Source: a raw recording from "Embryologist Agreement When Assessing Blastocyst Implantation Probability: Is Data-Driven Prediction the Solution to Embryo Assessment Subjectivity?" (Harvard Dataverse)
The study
The deposit holds 143 time-lapse recordings, each of one human IVF embryo. Its spreadsheets show that embryologists and a model graded the videos for implantation probability. There are no treatment or control groups.

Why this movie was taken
It is one of the collection, made as material for grading and not chosen for any particular event; it may be uneventful. This embryo's grade and outcome are not given. One living embryo lies in a round microwell of a time-lapse incubator (EmbryoScope-type, inferred). Grey is label-free transmitted light at a single focal plane, with no fluorescent marker; the large ring is the well wall. There are 469 frames, about 15.1 min apart (slightly uneven), from 0.7 h to 118.1 h on the instrument's clock; frame 100 = 25.5 h, 200 = 50.5 h, 300 = 75.5 h, 400 = 100.6 h. Clock zero is probably insemination (inferred). No stimulus is recorded; insemination method, culture conditions and pixel size are unknown. A later stretch with no embryo in view was cut. The video was compressed, shrunk to 360 px, given one fixed contrast and not registered; corner labels are blanked. Abrupt whole-field shifts in position, focus or brightness are probably from the instrument or dish handling.

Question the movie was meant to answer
What visible changes does this embryo undergo during culture, and when, that an observer could use to judge its implantation probability?

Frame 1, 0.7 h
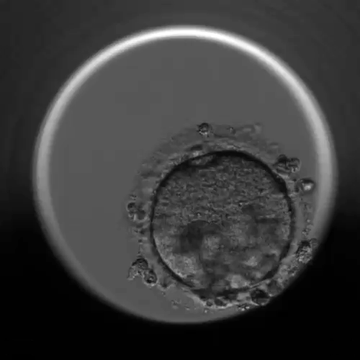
The system is a single human egg at the very start of development, enclosed by the zona pellucida, the glycoprotein shell that holds its future blastomeres together. Ragged clumps of small round cells cling outside the shell, probably cumulus or corona cells left after most were stripped away, which fits ICSI but does not prove it.

In human embryos generally, sperm-triggered calcium oscillations release the egg from metaphase II. It extrudes a second polar body, forms two pronuclei, and cleaves from about a day onward, running first on maternal RNA and protein. Embryonic genome activation around the 4–8-cell stage supports compaction, then a blastocyst with inner cell mass and trophectoderm. The recording tests whether this embryo follows that sequence, and its timing, symmetry and fragmentation are what graders would weigh.

At 0.7 h the egg is one undivided cell that nearly fills its shell. No pronuclei are visible, as expected if insemination was within the hour, so fertilization cannot yet be confirmed. A pale, lens-shaped pocket between egg and zona may hold the first polar body. The ooplasm is coarse and patchily dark, from clustered organelles or from adhering cells overlying it; one focal plane cannot separate these.

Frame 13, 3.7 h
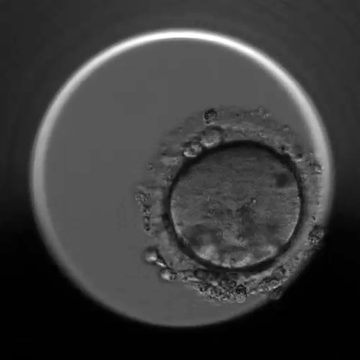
The egg is probably rounding up and drawing back from its zona, as activated eggs do when fluid collects in the perivitelline space. Its slightly flattened outline becomes nearly circular and a little smaller, though a focus change could account for part of this.

The pale pocket at the egg's margin gradually comes to lie outside the dark rim. By 3.7 h, distinct rounded bodies sit there: a larger one and a smaller, lobed one beside it. They may be the first polar body, perhaps fragmented, joined by a second. That timing fits exit from meiosis II, usually within a few hours of sperm entry, but I see no extrusion, and corona cells could look similar.

The coarse ooplasm smooths progressively from about 2 h, with the last rough region fading on one side. Organelle redistribution, or slow sinking or turning of the egg through the focal plane, could produce this. Dark patches persist in part, and no pronuclei are visible, so fertilization remains unconfirmed.

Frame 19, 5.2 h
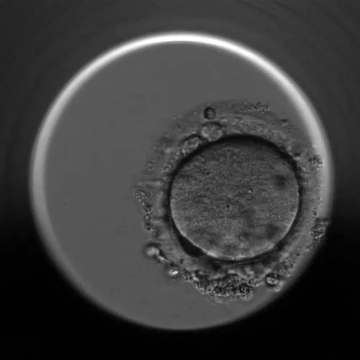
The egg is probably still settling after activation, pulling away from part of its zona. From about 4.5 h a narrow dark crescent opens along the margin opposite the two rounded bodies and is distinct by 5.2 h. The egg shifts slightly away from that side with little further loss of diameter, so the crescent could be perivitelline fluid collecting, the egg moving within its shell, or both.

The smaller, lobed body rounds into one smooth oval by 4.7 h, beside the larger one, which stays intact. A newly extruded second polar body might round up this way as its cortex relaxes after meiosis II. The pair therefore looks somewhat more like two polar bodies, but I saw neither pinch off, and attached corona cells remain possible.

The ooplasm continues to even out: the coarse central patches dissolve into fine granularity, leaving shadows mainly near the crescent side. No pronuclei are visible, which is unsurprising because in human zygotes they generally appear some hours later.

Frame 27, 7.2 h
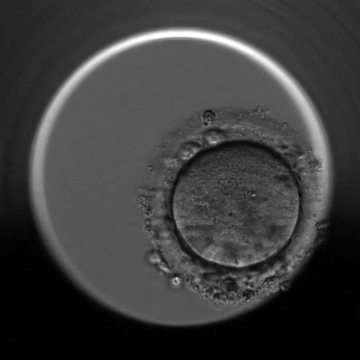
The egg remains a single cell, probably between finishing meiosis and assembling visible pronuclei, and its main change is a small resettling within its shell. The dark crescent narrows by 5.5 h and by 6.0 h has merged into a nearly even rim, while the egg's diameter barely changes. That weakens my earlier reading of steadily collecting perivitelline fluid. The egg more likely shifted or turned, or the fluid redistributed.

The smoother of the two bodies changes from a flattened oval to a rounder, more compact form between 5.5 and 6.0 h, opening a small gap from its neighbour, which stays granular. Both then hold steady. A relaxing or turning polar body could do this, but so could a corona cell, so the pair does not confirm meiotic completion.

Within the ooplasm, the dark patch near one edge fades, while broader shadows persist elsewhere. In human zygotes, sperm and egg chromatin are usually being enclosed in new nuclear envelopes around now, but no pronucleus is discernible.

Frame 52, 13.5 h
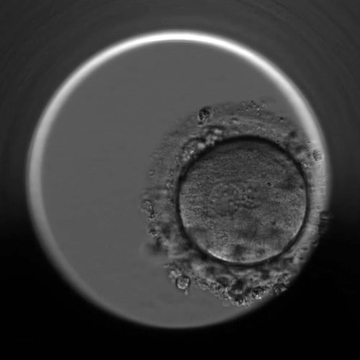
The egg has become a two-pronucleus zygote, the first strong sign of normal fertilization. Faint, grainy patches near the centre at 8.2–9.2 h resolve by 10.2 h into two round pronuclei. They lie close together at first and are clearly touching by 11.5 h. They remain side by side at 13.5 h, with no sign of envelope breakdown.

Each pronucleus contains several small dots, probably nucleolus precursor bodies. At 12.5–13.5 h those in one pronucleus seem to gather toward its partner, although a single focal plane makes counting and alignment uncertain. In human zygotes, microtubules from the sperm-derived centrosome and dynein bring the pronuclei together, while their DNA replicates before mitosis. Neither process is visible here.

Two pronuclei imply that meiosis II finished, so a second polar body was probably extruded. The two bodies beside the egg turn lumpy between 9.2 and 10.2 h, which could be polar-body fragmentation, degenerating corona cells or refocusing; their identity stays open.

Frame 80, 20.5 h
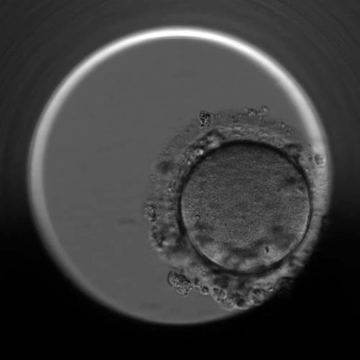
The zygote has left its pronuclear stage and is entering its first mitosis. Both pronuclei are still outlined and touching at 19.8 h. At 20.0 h one has gone and its partner is a fading granular patch, and by 20.3 h neither can be found in the still-undivided cell. Losing one pronucleus about 15 minutes before the other, while the cell margin stays sharp, favours nuclear envelope breakdown over a focus shift. In mitosis generally, CDK1-cyclin B phosphorylates lamins and pore proteins, freeing the chromosomes for the spindle; here neither is visible.

Before this, the pair turns slightly and overlaps less, and the outlines become clearer by 17.0 h, through growth, reorientation or both. The nucleolus precursor bodies are scattered at 17.0 h, which weakens my earlier suggestion of gathering. By 19.3 h they look fewer and larger, several near the shared border, probably from fusion and clustering with chromatin. In human zygotes they disassemble at envelope breakdown, and cleavage usually follows within a few hours.

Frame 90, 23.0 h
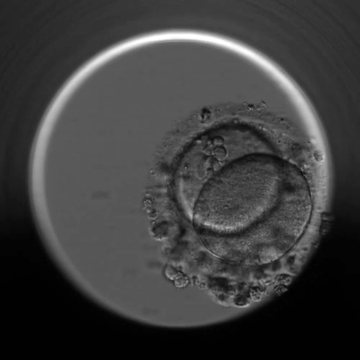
The zygote has completed its first cleavage. It stays a single round cell through 21.8 h, while the mitotic spindle is presumably separating the chromosomes out of sight, becomes slightly oval at 22.0 h, and is two blastomeres by 22.3 h. In dividing cells generally, a RhoA-driven actomyosin ring pinches the cell in two; the furrow itself falls between these images.

The two cells lie partly one above the other, so their outlines cross and the oval between them is most likely their overlap rather than a third cell or a small blastomere. Each spans roughly 0.8–0.9 of the zygote's diameter, which fits near-equal halves, although the tilt makes symmetry hard to judge. Division about two hours after pronuclear loss agrees with my envelope-breakdown reading. About 22 h is early if clock zero is insemination, just ahead of the 23–29 h range of one reference set of euploid embryos [PMC11540439].

By 23.0 h a cluster of small rounded bodies is distinct over one blastomere. That blastomere has moved under the place where the two bodies lay beside the egg, and they are no longer seen at the margin. The cluster is therefore most likely those bodies, probably fragmented polar bodies inside the zona, perhaps with some cytoplasmic fragments shed at cleavage. Neither daughter shows a clear nucleus yet.

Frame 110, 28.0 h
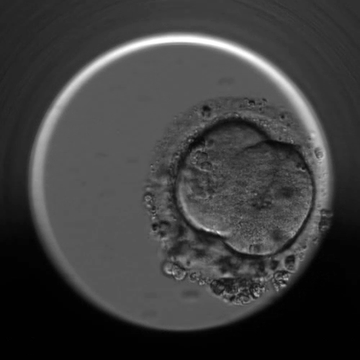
The embryo stays at two cells, and its sister blastomeres relax from mitotic rounding and press together. Through 24.8 h both remain rounded, with their overlapping outlines crossing. By 25.5 h those inner outlines have largely disappeared and the pair shares one broad contour with shallow clefts. After cytokinesis, falling cortical tension and cell–cell adhesion probably let the contact spread; a tilted interface or slight refocus could also hide the boundary. The clefts persist and are somewhat deeper at 27.3–28.0 h, so this is partial flattening followed by slight re-rounding, not fusion or morula-stage compaction.

Small round dots appear near the centre at 24.8 h and are clearest at 25.5–26.3 h. They may be nucleolus precursor bodies in a re-formed interphase nucleus, but no nuclear envelope is distinct and they blur again later.

The cluster of small bodies persists but becomes less distinct as some lie nearer the margin, so fragment resorption cannot be inferred. No second cleavage occurs.

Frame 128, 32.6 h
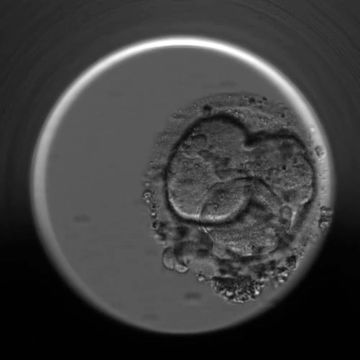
The embryo has begun its second round of cleavage, one blastomere dividing ahead of its sister. First, both cells re-round. From 29.5 h their buried outlines re-emerge, and by 31.1–31.8 h they cross sharply, as they did just after first cleavage. The dot cluster near the centre fades over the same hours, which would fit nucleolar and nuclear envelope disassembly. Mitotic rounding, driven by cortical actomyosin tension and weakened contact, probably explains the change.

Between 31.8 and 32.6 h the blastomere nearer the well wall is replaced by two smaller cells with a cleft between them, while the other seems to keep its size. I therefore count three cells, though overlap could hide a fourth. The new cells have uneven outlines, probably from cortical activity after cytokinesis, and a small round body sits between them, possibly a fragment.

The two-cell stage lasted about 10 h, long enough for a full cell cycle and against abnormal direct cleavage. Brief asynchrony is common in human embryos.

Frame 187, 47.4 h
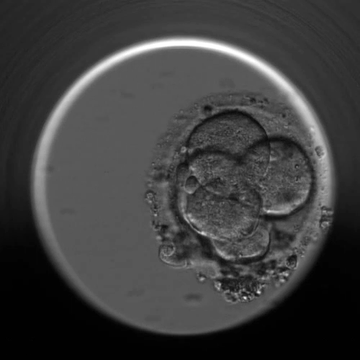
The embryo completes its second cleavage, spends about 14 h at four cells, and has probably begun the third round. The lagging blastomere is still whole at 33.1 h and has divided by 33.3 h, about an hour or less after its sister, so this round is nearly synchronous. As it splits, the cluster of small bodies that lay over it slips into the new cleft at one side, where it stays; these are probably polar-body remains and a few fragments. By about 35–37 h the four cells have rearranged into a compact, roughly tetrahedral group, two of them stacked, so their crossing outlines are overlaps rather than extra cells.

From 37.6 to 44.9 h the cell arrangement barely changes. Contacts broaden slightly and boundaries soften, as expected of interphase cells with relaxed cortices, presumably copying DNA. In human embryos, major genome activation generally begins around this stage; it is not visible here.

From about 45–46 h the cells round up and their outlines cross sharply. Four are still present at 47.1 h; by 47.4 h the stacked pair is replaced by more, smaller profiles, including a small cell at the outer edge. I count probably five cells, though overlap or a large fragment could mislead. Division after a full-length cycle fits orderly development.

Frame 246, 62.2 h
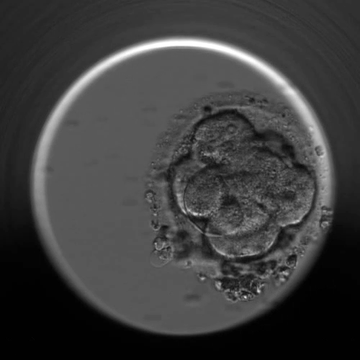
The embryo runs through its third cleavage in little more than an hour and then spends about 13 h in what is probably interphase at about eight cells. Five cells persist at 47.9 h, two more blastomeres have cleaved by 48.1–48.4 h, and by 48.6 h I count at least seven profiles, probably eight with stacking hiding some. Such a short round means the four blastomeres cycled nearly in step. Cleavage adds no volume, so each daughter is smaller.

From 52.4 to 57.1 h the central cells flatten together and their borders blur, as after the earlier divisions. This probably reflects cortical relaxation and E-cadherin-based contact spreading, but the outer clefts stay deep, so the embryo has not compacted.

From about 60 h the borders sharpen again, and by 62.2 h two central cells have rounded and drawn apart, leaving a dark gap between them. They can be followed back as neighbours, so this looks like rounding ahead of the fourth round rather than a finished division, and I see no new cell yet. In human embryos, sustained division past eight cells depends on the activated embryonic genome, so further cleavage would be encouraging.

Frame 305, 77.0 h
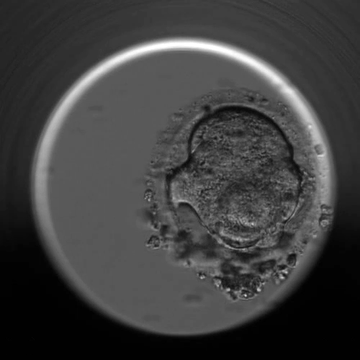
The embryo runs through its fourth cleavage round and then compacts into a morula. The first division of the round is visible at 63.2–63.7 h, when a cleft splits a cell at the lower margin into two, and smaller cells appear at the opposite margin by 64.4 h. At 64.7 and 67.2 h the cells are rounder, sharper and smaller, with roughly ten or more profiles. About 14–15 h separate this from the third round, and continued division past eight cells fits an activated embryonic genome.

Compaction follows quickly: inner borders blur at 69.4 h, and by 71.9 h most outer clefts have closed into one nearly smooth contour. This differs from the earlier partial flattening between divisions. In mouse and human embryos, actomyosin tension at the cell–medium surface, with E-cadherin holding contacts, pulls cells together; polarization then prepares outer cells for trophectoderm.

One rounded cell or lobe stays outside the mass at 69.4–74.5 h. By 77.0 h this dome has broadened and its inner boundary has blurred, but clefts still flank it, so its incorporation is only partial. A side lobe remains and a gap opens beneath it, so compaction is uneven. Small bodies along the margin may be excluded fragments. I see no convincing blastocoel.

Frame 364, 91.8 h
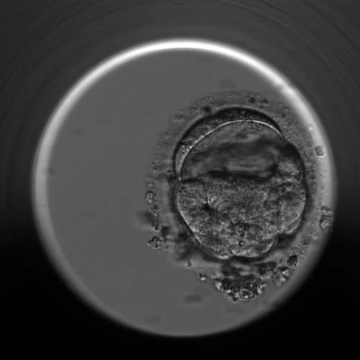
The embryo has begun blastulation: its outer cells now enclose a fluid cavity, the blastocoel. At first compaction is still being reworked. A rounded cell or large fragment stands out at the margin at 79.5 h, and by 82.0 h the side lobe and its gap have closed into a smoother contour, while the dome stays a distinct lobe through 84.5 h.

A faint arc under the dome at 86.7 h may be the first cell separation. A small clear space opens there at about 88.3 h, more join it by 89.3 h, and by 90.8 h one cavity spans most of the embryo's width, with the dome thinned into a crescent-shaped wall. In mouse embryos, trophectoderm Na⁺/K⁺-ATPase draws water inward, tight junctions seal it in, and microlumens merge into one; a similar process is likely here.

The embryo barely enlarges by 91.8 h, so this is an early blastocyst. The remaining cell mass cannot yet be divided into inner cell mass and trophectoderm. Cavitation from about 88 h is early, at or just before the start of the 89–109 h range of one euploid reference set if clock zero is insemination [PMC11540439], usually a favourable sign.

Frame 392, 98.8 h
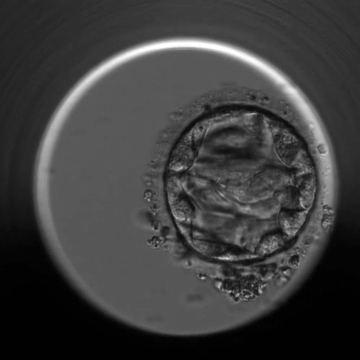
The embryo becomes an expanding blastocyst as the blastocoel takes over most of its interior. At 93.0 h clefts open between cells of the formerly solid mass; by 94.0 h the cavity has broadened into it, leaving cells mainly along the wall. By 95.3 h the embryo is rounder and about a tenth wider than at 91.8 h. Continued fluid pumping behind tight junctions probably inflates it and stretches the trophectoderm.

From 94.3 h the crescent-shaped wall over the cavity thickens into a lens bulging inward. Between 95.5 and 96.3 h it gives way to two cells flanking a thin strip, probably a wall cell rounding up and dividing, though no furrow is clear.

Inflation peaks at 96.3 h; by 96.5–96.8 h the diameter has dropped about 12%, roughly a third of the volume, and the outline is angular. Recovery starts at once: about half the loss is regained by 97.5 h and all by 98.8 h. The cavity persists, so this is a partial collapse, milder than the 50% volume loss that most studies require [PMC10546075]. A transient junctional leak, perhaps opened by the dividing wall cell, or actomyosin contraction could cause it. Rapid recovery implies a resealed, pumping epithelium.

At 98.8 h chunky cells still bulge inward. A faint rounded patch could be inner cell mass or wall cells seen face-on.

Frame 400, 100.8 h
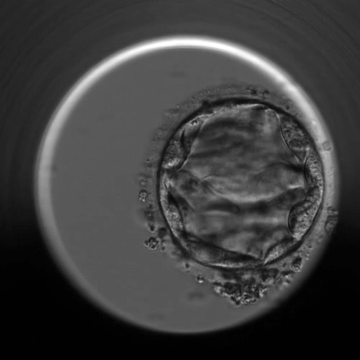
The blastocyst keeps inflating after its collapse, and the wall cells are stretched thinner. Its diameter rises steadily by about 9% in two hours, roughly 30% more volume if it is near-spherical, with no further collapse. Continued ion-driven fluid entry behind a sealed trophectoderm probably powers this. Debris adhering outside moves outward with the margin, so the zona is probably being stretched too.

The bulky cells on the side nearest the well wall become broader and flatter, and by 100.8 h the wall between two of them is a thin strip. Cells spread under tension in this way, though some bulges remain. A round body projecting into the cavity there is sharpest at 99.5 h, turns lumpy, and is gone from view by 100.8 h. It could be a briefly rounded cell, a bleb or a cell leaving focus.

The faint rounded patch I considered as possible inner cell mass fades as the wall stretches, favouring wall cells seen face-on. No inner cell mass is clearly visible, but it may lie outside this plane.

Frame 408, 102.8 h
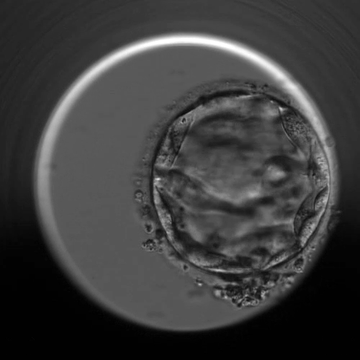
The blastocyst keeps inflating at an undiminished pace. Its diameter grows steadily by another 7–9% in two hours, roughly a quarter more volume if near-spherical, and it does not collapse. Sustained growth implies that the trophectoderm is still pumping and sealed. Debris outside the embryo is pushed outward less than the margin itself, so the zona between them is probably being stretched thinner.

The wall cells yield to this pressure. A lobed cell on the side away from the well wall becomes a flatter wedge with a taut, nearly straight inner face, and the bulges opposite become shallower.

A rounded body emerges near the wall beside the well from 101.0 h, is distinct by 101.5 h and persists to 102.8 h. It is blurred, so it probably lies above or below focus. It could be a trophectoderm cell rounding for mitosis, a bleb or a vacuole; no division is seen. A curved ridge still spans the embryo, perhaps a cell border or strand, and no inner cell mass can be identified.

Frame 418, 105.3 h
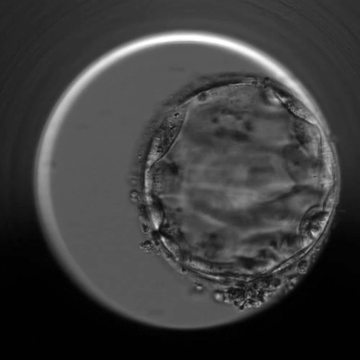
The blastocyst keeps inflating, now perhaps a little more slowly: its diameter grows by another 6–9% over 2.5 h without collapsing, so the trophectoderm is still sealed and probably still pumping. The debris outside is again displaced less than the embryo's margin, consistent with a thinning zona.

Individual wall cells change shape as the whole epithelium stretches. The rounded body near the well wall fades from 103.6 h and cannot be found by 104.6 h, which fits a cell or bleb flattening or leaving focus. On the opposite side, a rounded profile appears below the wedge-shaped cell at 103.6 h, then becomes broader and fainter. Below that, a strip of wall has become two bulges joined at a narrow point by 105.3 h. This could be a division or a tightened cell border, but no furrow is seen. A lower wall cell beside the well also becomes rounder and lumpier by 105.3 h, perhaps approaching mitosis or blebbing.

The curved ridge breaks into fainter lines, favouring stretched wall borders over one strand. No inner cell mass is identifiable.

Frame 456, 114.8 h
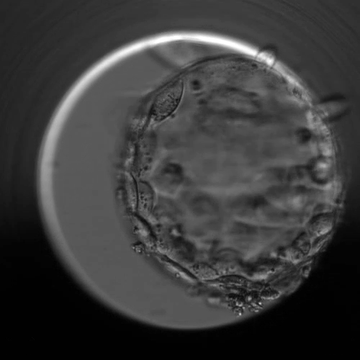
The blastocyst becomes well expanded and its wall starts to push lobes outward, as if testing the zona. Inflation slows rather than stopping: diameter grows about 14% to 110.8 h, slips back by about 3% by 112.9 h, then rises again, ending some 16% above 105.3 h. A stiffening zona, slower pumping or small leaks could explain this; no full collapse is seen. The gap between embryo and debris narrows, consistent with further zona thinning.

Pale, smooth lobes appear outside the embryo. The first emerges beside the well wall at 106.8–107.1 h, is present through 111.6 h, then disappears while the embryo is slightly smaller, when a crumpled, thickened wall cell lies just inside the same spot. It re-emerges there at 114.4 h as the embryo refills. A blurred lobe elsewhere, hinted at 108.3 h and distinct by 108.8 h, persists, and another beside the well appears at 114.6 h. A lobe that comes and goes at one site with swelling is probably a trophectoderm projection or bleb pushed through a small gap in the zona, but I see no opening and the cells have not hatched.

The wedge-shaped cell rounds into a compact granular lens, while bulges near the well flatten. More small profiles line the lower wall, suggesting proliferation. The inner cell mass remains unidentified.

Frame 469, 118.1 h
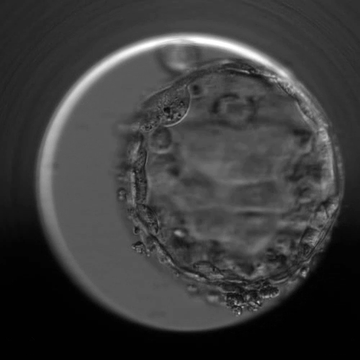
The blastocyst stops inflating and shrinks slightly, about 2–4% in height, as its outer projections withdraw. The two lobes beside the well wall become pointed or elongated at 115.3 h and are gone by 115.8 h, when the nearby wall edge again thickens and pulls inward. The blurred lobe that appeared before 109 h, away from the well wall, becomes a more compact round body by 118.1 h. Transient trophectoderm projections that retract as pressure falls or actomyosin contracts would fit, and their reversibility argues against committed hatching so far. The large cavity persists, so this is no full collapse.

The wedge-shaped cell lengthens until about 116.6 h, then bulges inward with darker granules by 118.1 h, as the strained wall probably relaxes. Near the well wall, a ball-shaped cell at 114.8–115.8 h becomes elongated at 116.1 h and is replaced by two round profiles side by side at 116.6–117.1 h. This may be a trophectoderm cell completing mitosis, although it lies out of focus. A rounded body also appears beside the wedge-shaped cell from 117.6 h, and a blurred ring sharpens inside the embryo; either could be a rounding cell.

The recording ends with an expanded, unhatched blastocyst, favourable for timing and expansion; its inner cell mass remains ungradable in this plane.

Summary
A fertilized human egg divides without growing, starting on maternal stores and then relying on its own genome. Its cells then adhere into a morula and build a sealed, fluid-pumping epithelium, the trophectoderm. Molecular steps here are inferred from other work.

This egg showed two pronuclei by 10.2 h and lost both between 19.8 and 20.3 h. It reached two cells by 22.3 h, three by 32.6 h, four by 33.3 h, probably five by 47.4 h and about eight by 48.6 h; the fourth round began at about 63.2 h. Blastomeres re-rounded around divisions and spread their contacts between them. Most clefts closed by 71.9 h, although one dome stayed distinct through 84.5 h. A small space at about 88.3 h became one blastocoel by 90.8 h. After a brief partial collapse (96.3–96.8 h, recovered by 98.8 h), the blastocyst inflated and thinned its wall, slowed, dipped slightly at 111–113 h, refilled, and shrank slightly at the end. It finished at 118.1 h expanded, with no clear hatching.

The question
The movie answers this partly. It shows the sequence and timing of changes graders use: two pronuclei (10.2–19.8 h), first cleavage with near-equal cells (22.3–23.0 h), a roughly 10-hour two-cell stage with no direct cleavage, a nearly synchronous second round and a 14-hour four-cell stage, a third round of little more than an hour, few probable fragments, compaction (69.4–71.9 h), cavitation (88.3–90.8 h) and expansion (98.8–114.8 h). If clock zero is insemination, many of these, including pronuclear loss, first cleavage, compaction and cavitation, fall at or before the earliest 3% of one reference set of euploid embryos [PMC11540439]. Most are favourable. Uneven compaction is ambiguous, and so is the partial collapse: pooled studies link collapse to fewer pregnancies, but most define it as about half the volume, more than was lost here [PMC10546075]. Cell counts from five upward are approximate because cells overlap. The inner cell mass never became identifiable, and its absence from this plane does not show that it is missing. Grade and outcome are unknown, so implantation itself cannot be judged.

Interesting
1. The blastocoel opened beneath the late-joining dome (86.7–90.8 h). Weak or late adhesion there may favour fluid accumulation, as contact fracturing does in mouse. Confidence is low: one embryo, one plane. Test: multi-plane imaging of donated embryos with E-cadherin and ZO-1 staining, comparing compaction order with cavity site.

2. The blastocyst lost about a third of its volume within half an hour (96.3–96.8 h), recovered in two hours, then inflated steadily. Just before, the wall over the cavity thickened into a lens and gave way to two cells (94.3–96.3 h), so a dividing wall cell may have opened a leak. I am sure of the event, but not its cause; actomyosin contraction is the rival. Test: membrane and ZO-1 imaging with dextran leak assays, and ROCK or Na⁺/K⁺-ATPase inhibition in research embryos.

3. A smooth lobe beside the well wall emerged at about 107 h, withdrew by 112.1 h as the embryo dipped in size, returned at the same spot at 114.4 h as it refilled, and was gone by 115.8 h as it shrank. A second appeared and vanished with it (114.6–115.8 h); a blurred lobe elsewhere persisted. These are probably trophectoderm projections driven by pressure through small gaps in the zona. Confidence is fairly good that they are embryonic, low that they crossed the zona. Test: frequent focal stacks with membrane, actin and zona labels.

